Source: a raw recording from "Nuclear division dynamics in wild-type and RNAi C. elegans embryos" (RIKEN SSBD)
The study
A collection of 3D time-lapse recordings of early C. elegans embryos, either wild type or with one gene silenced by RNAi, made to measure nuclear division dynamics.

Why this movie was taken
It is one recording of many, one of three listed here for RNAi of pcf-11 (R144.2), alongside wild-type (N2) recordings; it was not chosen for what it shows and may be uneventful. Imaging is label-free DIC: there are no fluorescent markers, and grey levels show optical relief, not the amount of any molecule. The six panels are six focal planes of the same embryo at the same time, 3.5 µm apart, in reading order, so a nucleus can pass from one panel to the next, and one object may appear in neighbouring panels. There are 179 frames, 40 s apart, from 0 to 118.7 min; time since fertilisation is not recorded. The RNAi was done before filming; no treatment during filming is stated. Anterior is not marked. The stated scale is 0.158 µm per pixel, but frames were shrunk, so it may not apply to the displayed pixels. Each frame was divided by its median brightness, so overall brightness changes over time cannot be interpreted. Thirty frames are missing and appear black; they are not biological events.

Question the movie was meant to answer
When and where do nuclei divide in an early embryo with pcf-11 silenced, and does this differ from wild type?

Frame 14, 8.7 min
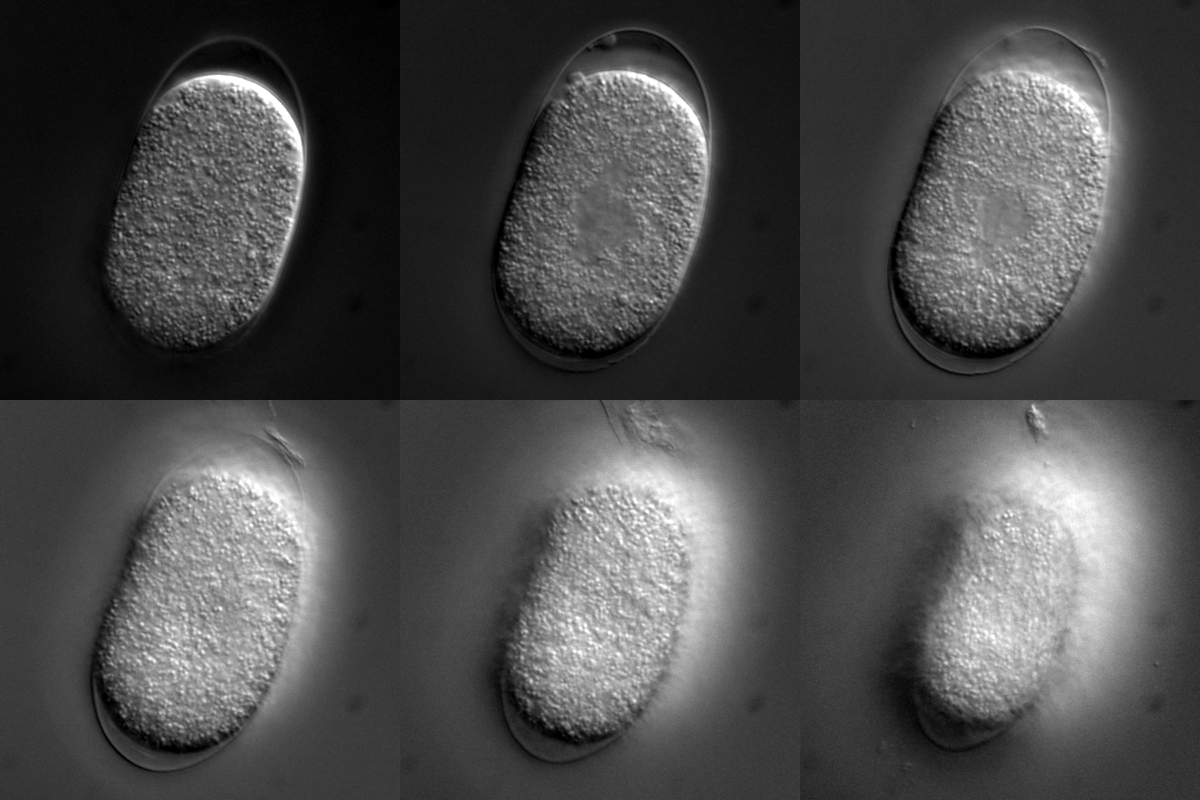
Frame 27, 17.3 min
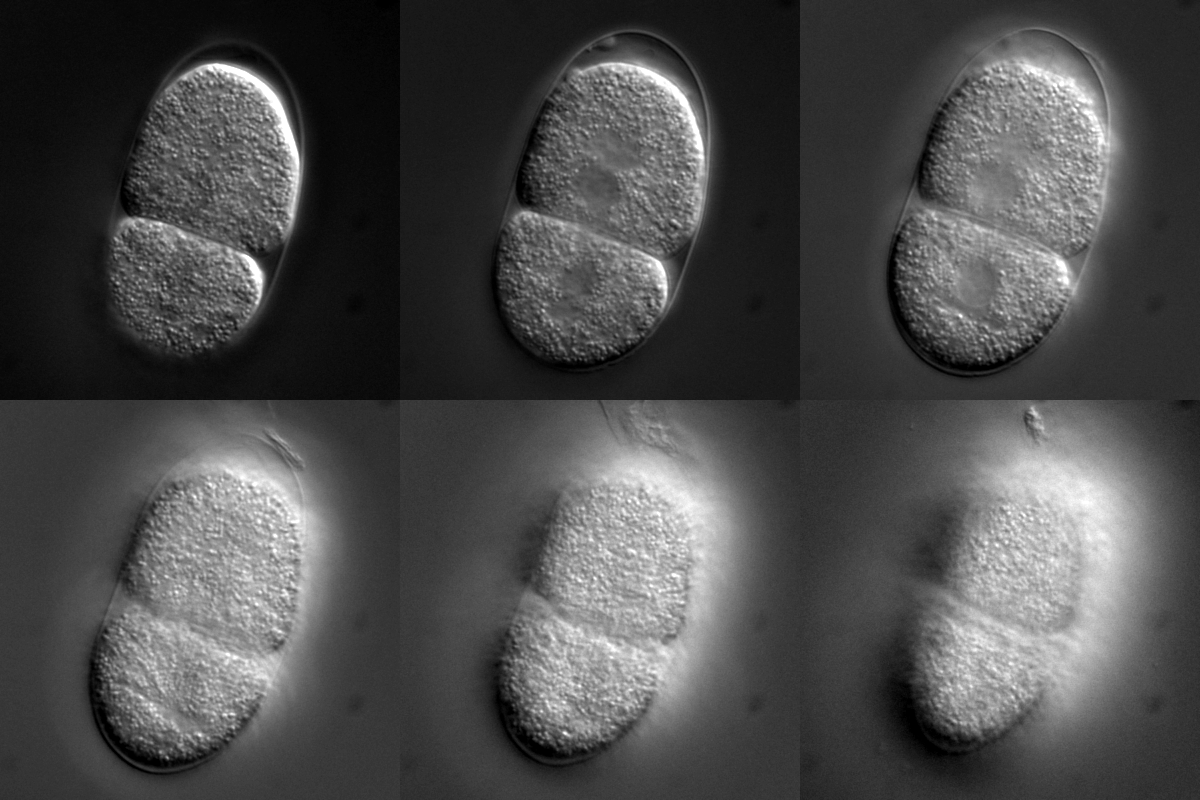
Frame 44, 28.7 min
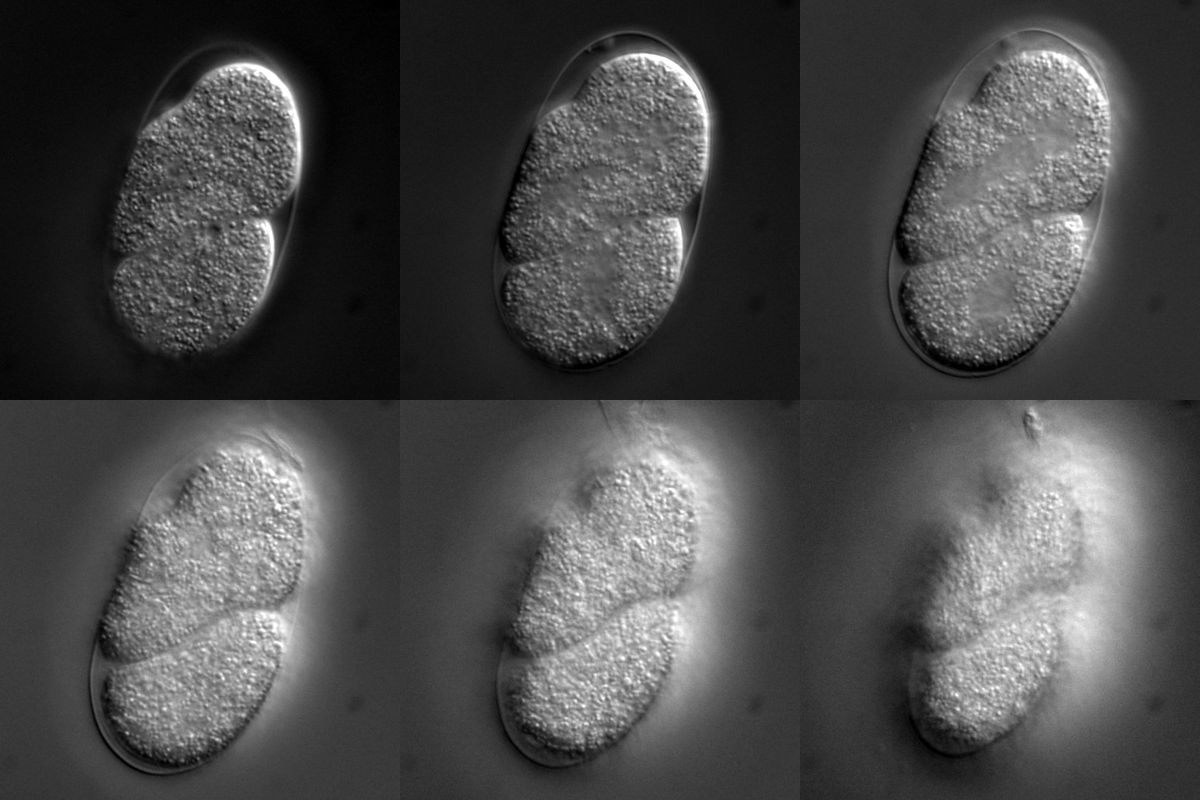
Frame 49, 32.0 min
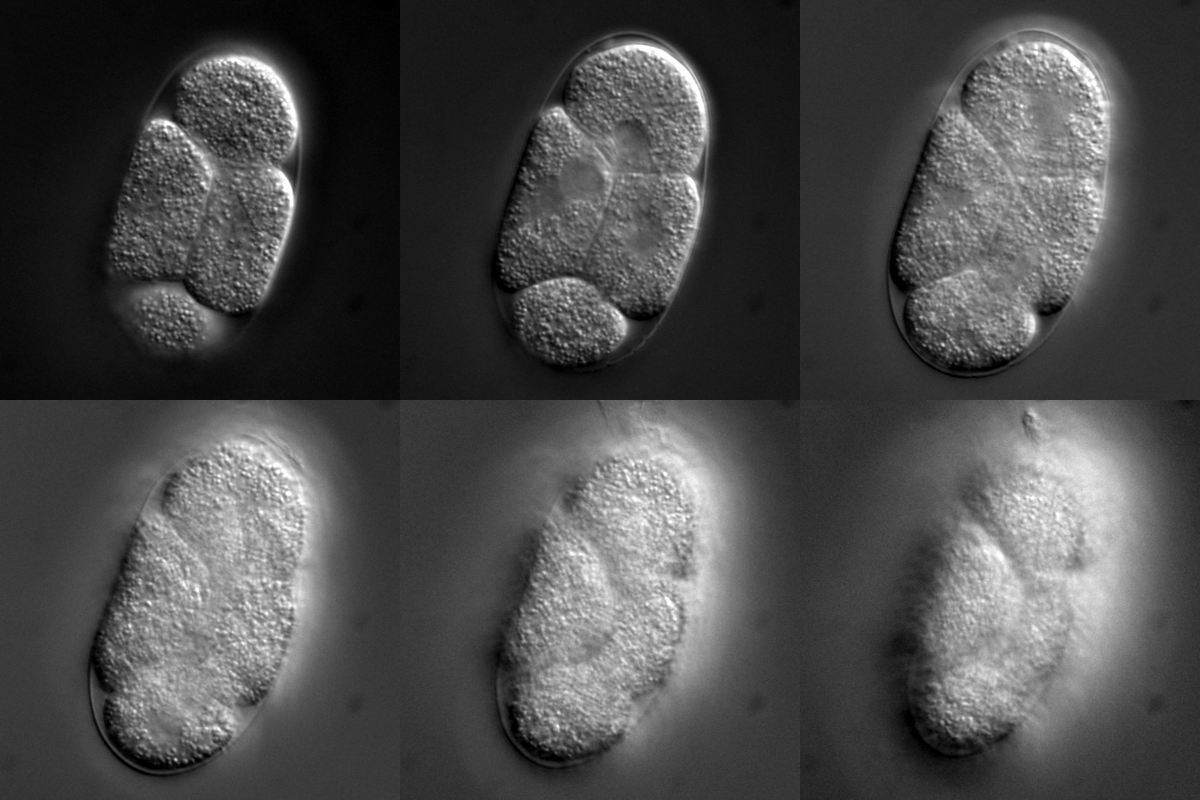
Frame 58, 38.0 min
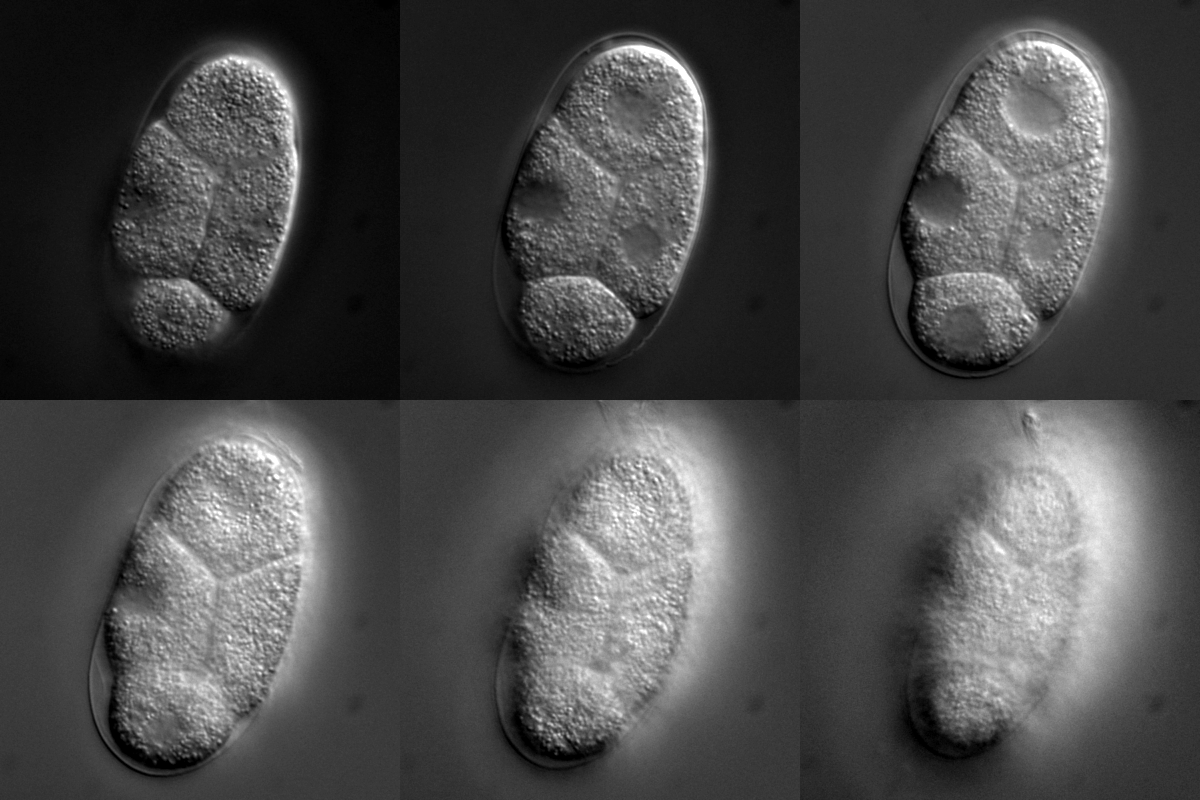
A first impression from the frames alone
The early AB cycle is slow against the collection's wild type, but the E- and MS-daughter cycles match published wild-type values, so one uniform slowdown does not fit easily. From these frames, AB breakdown (24.7-26.7 min) to ABa/ABp breakdown (about 44 min) takes about 18 min. The earlier notes put it at 13-14 min in three wild-type recordings and about 17 min in a second pcf-11 embryo. The E-daughter cycle (about 42-44 min) and MS-daughter cycle (about 23 min) instead match the cited wild-type values of about 42 and 22-24 min. If a cool room stretched everything by about a third, the temperature-corrected E cycle would be about 32 min, which is the value cited for embryos lacking WEE-1.1, and the MS-daughter cycle would be about 17 min. Either the early cycles alone are slow, or both later lineages are relatively fast, or the published filming temperature differs from this collection's. The E:MS ratio of about 1.9 looks normal and argues against an E-specific loss. The earlier conclusion that the E delay is preserved therefore depends on which clock is used as reference.

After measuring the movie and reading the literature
Early divisions slow, later ones near normal speed
In three worm embryos with pcf-11 silenced, the early cell cycles took about a fifth longer than in three wild-type embryos filmed years earlier, but the next AB-cell cycle was close to normal, most clearly in two of the three; whether the silencing or the filming conditions caused this is untested.

Two things must be said first. The test that would decide the cause, both genotypes filmed together at a recorded temperature, does not exist here: the wild types date from 2003 and the pcf-11 embryos from 2007. And one of three pcf-11 embryos speaks against the E part of the claim.

The observation itself stands. In the main movie AB to ABa/ABp breakdown takes 18.0 min, the E-daughter cycle 43-44 min and the MS-daughter cycle about 23 min. The suggested refutation was that this collection's wild types might have E and MS cycles a quarter shorter. In the two of three wild types where E could be followed they do not: E daughters take about 41 min and MS daughters 21-22 beside AB cycles near 14. Published values of 40-42 and 22-24 min fit these controls.

The AB lineage gives a test without lineage calls. From AB to AB8 breakdown three of three pcf-11 embryos take 53.3-56.3 min against 44.7-46.3 in three wild types, a ratio of 1.20. The next cycle takes 25.3-28.0 min against 25.3 in every wild type, 1.05. "About a third" suits this embryo's AB cycle (1.28), not the group (1.22).

Against a tidy story: the embryo from the other day is nearly uniform (AB 1.14, AB8 1.11, E daughters 46-49 min). In the main movie the slowing jumps, 1.28, 1.09, 1.34. The sister's E daughters differ, 36 and 42 min. One unresolved wild-type candidate would give 36 min. One E daughter of the main movie has an ambiguous back-track.

Each panel is a single focal plane, so no projection made the result, and brightness scaling does not move event times. Black frames, mitotic smoothing and a lower detector threshold for the pcf-11 movies can shift late events by one or two frames. That cannot make an 8-10 min early difference, but it is comparable with the small AB8 difference.

A steady cold room is therefore unlikely as sole cause in the two same-day embryos. Warming during filming, or sickness acting on early cycles, remains open. A speculative reading is partial loss of zygotic lengthening: wee-1.1 message is reported only in E and the eight AB descendants, the cells least stretched here. No expression was measured. I found no paper reporting these timings for pcf-11, and the collection's own paper was not located.

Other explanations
1. Constant cooler temperature: should stretch all cycles about equally (inference). For: wild type filmed in 2003, RNAi in 2007; 070125_03 nearly fits. Against: AB8 1.00-1.07 after 1.19-1.24 in the two 070424 embryos; their E/AB 2.1-2.4. 20% as sole cause.
2. Temperature rising during filming: right sign, would act on a whole session, and both clear embryos share one day. Against: the AB4 cycle, ending near 80 min, is still slowed 1.34 in main and about 1.15 in its sister. No temperature record; cannot be tested. 25%.
3. General sickness slowing maternally driven early cycles, later cycles limited by other steps: fits; no test here. 30%.
4. Slowing plus partial loss of zygotically driven lengthening: see novel_case. 15%.
5. Measurement or identity error: mitotic smoothing and black frames move ends by 1-2 frames; the tracking threshold was lower for pcf-11 (0.65) than wild type (0.8) movies and wave windows were set by hand. This can bias late waves by a frame or two (about 1 min), not the 8-10 min AB-to-AB8 difference, but a 1-2 min difference in AB8 is near its reach. It could also change single E values. 10%.

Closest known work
Nearest opened: PMC4152275 (passages only). It gives Ea/Ep 40-42 min and MS daughters 22-24 min; in wee-1.1 mutants 2E falls from 42 to 32 min with 2MS unchanged; wee-1.1 message detected only in E and the eight AB descendants. Same: our wild-type E and MS values match. Left as new: early slowing with less-stretched AB8 and E-daughter cycles in pcf-11 embryos, as timings only.
Not opened, abstracts only: PMC12394406, Arrhenius-like temperature scaling of early cycles, Q10 about 2.8; PMC4501849, large RNAi screen of division timing, pcf-11 content unchecked; PMC9641140, gap phases in embryonic cycles; PMC1175842, nucleus detection in DIC, method only.

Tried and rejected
The tracked nucleus at (178,287) in main, ending about frame 162, was first taken as an E daughter; nuclei seen in plane 3 at frames 166-172 replaced it, but the back-track from one of them leads to the same place, so this identity is not fully secure. Using frame 162-165 instead would shorten that daughter's cycle to about 36-38 min, still not stretched. E daughters of 030213_03 were ambiguous and not used. MS-daughter cycles in the other two pcf-11 movies were not used, mothers not securely identified. Sheets from checks were never displayed (picture limit), so late events in four movies rest on plane-3 overviews and tracking numbers. Not run: blind rescoring, equal detector thresholds for both genotypes, the fourth wild type.

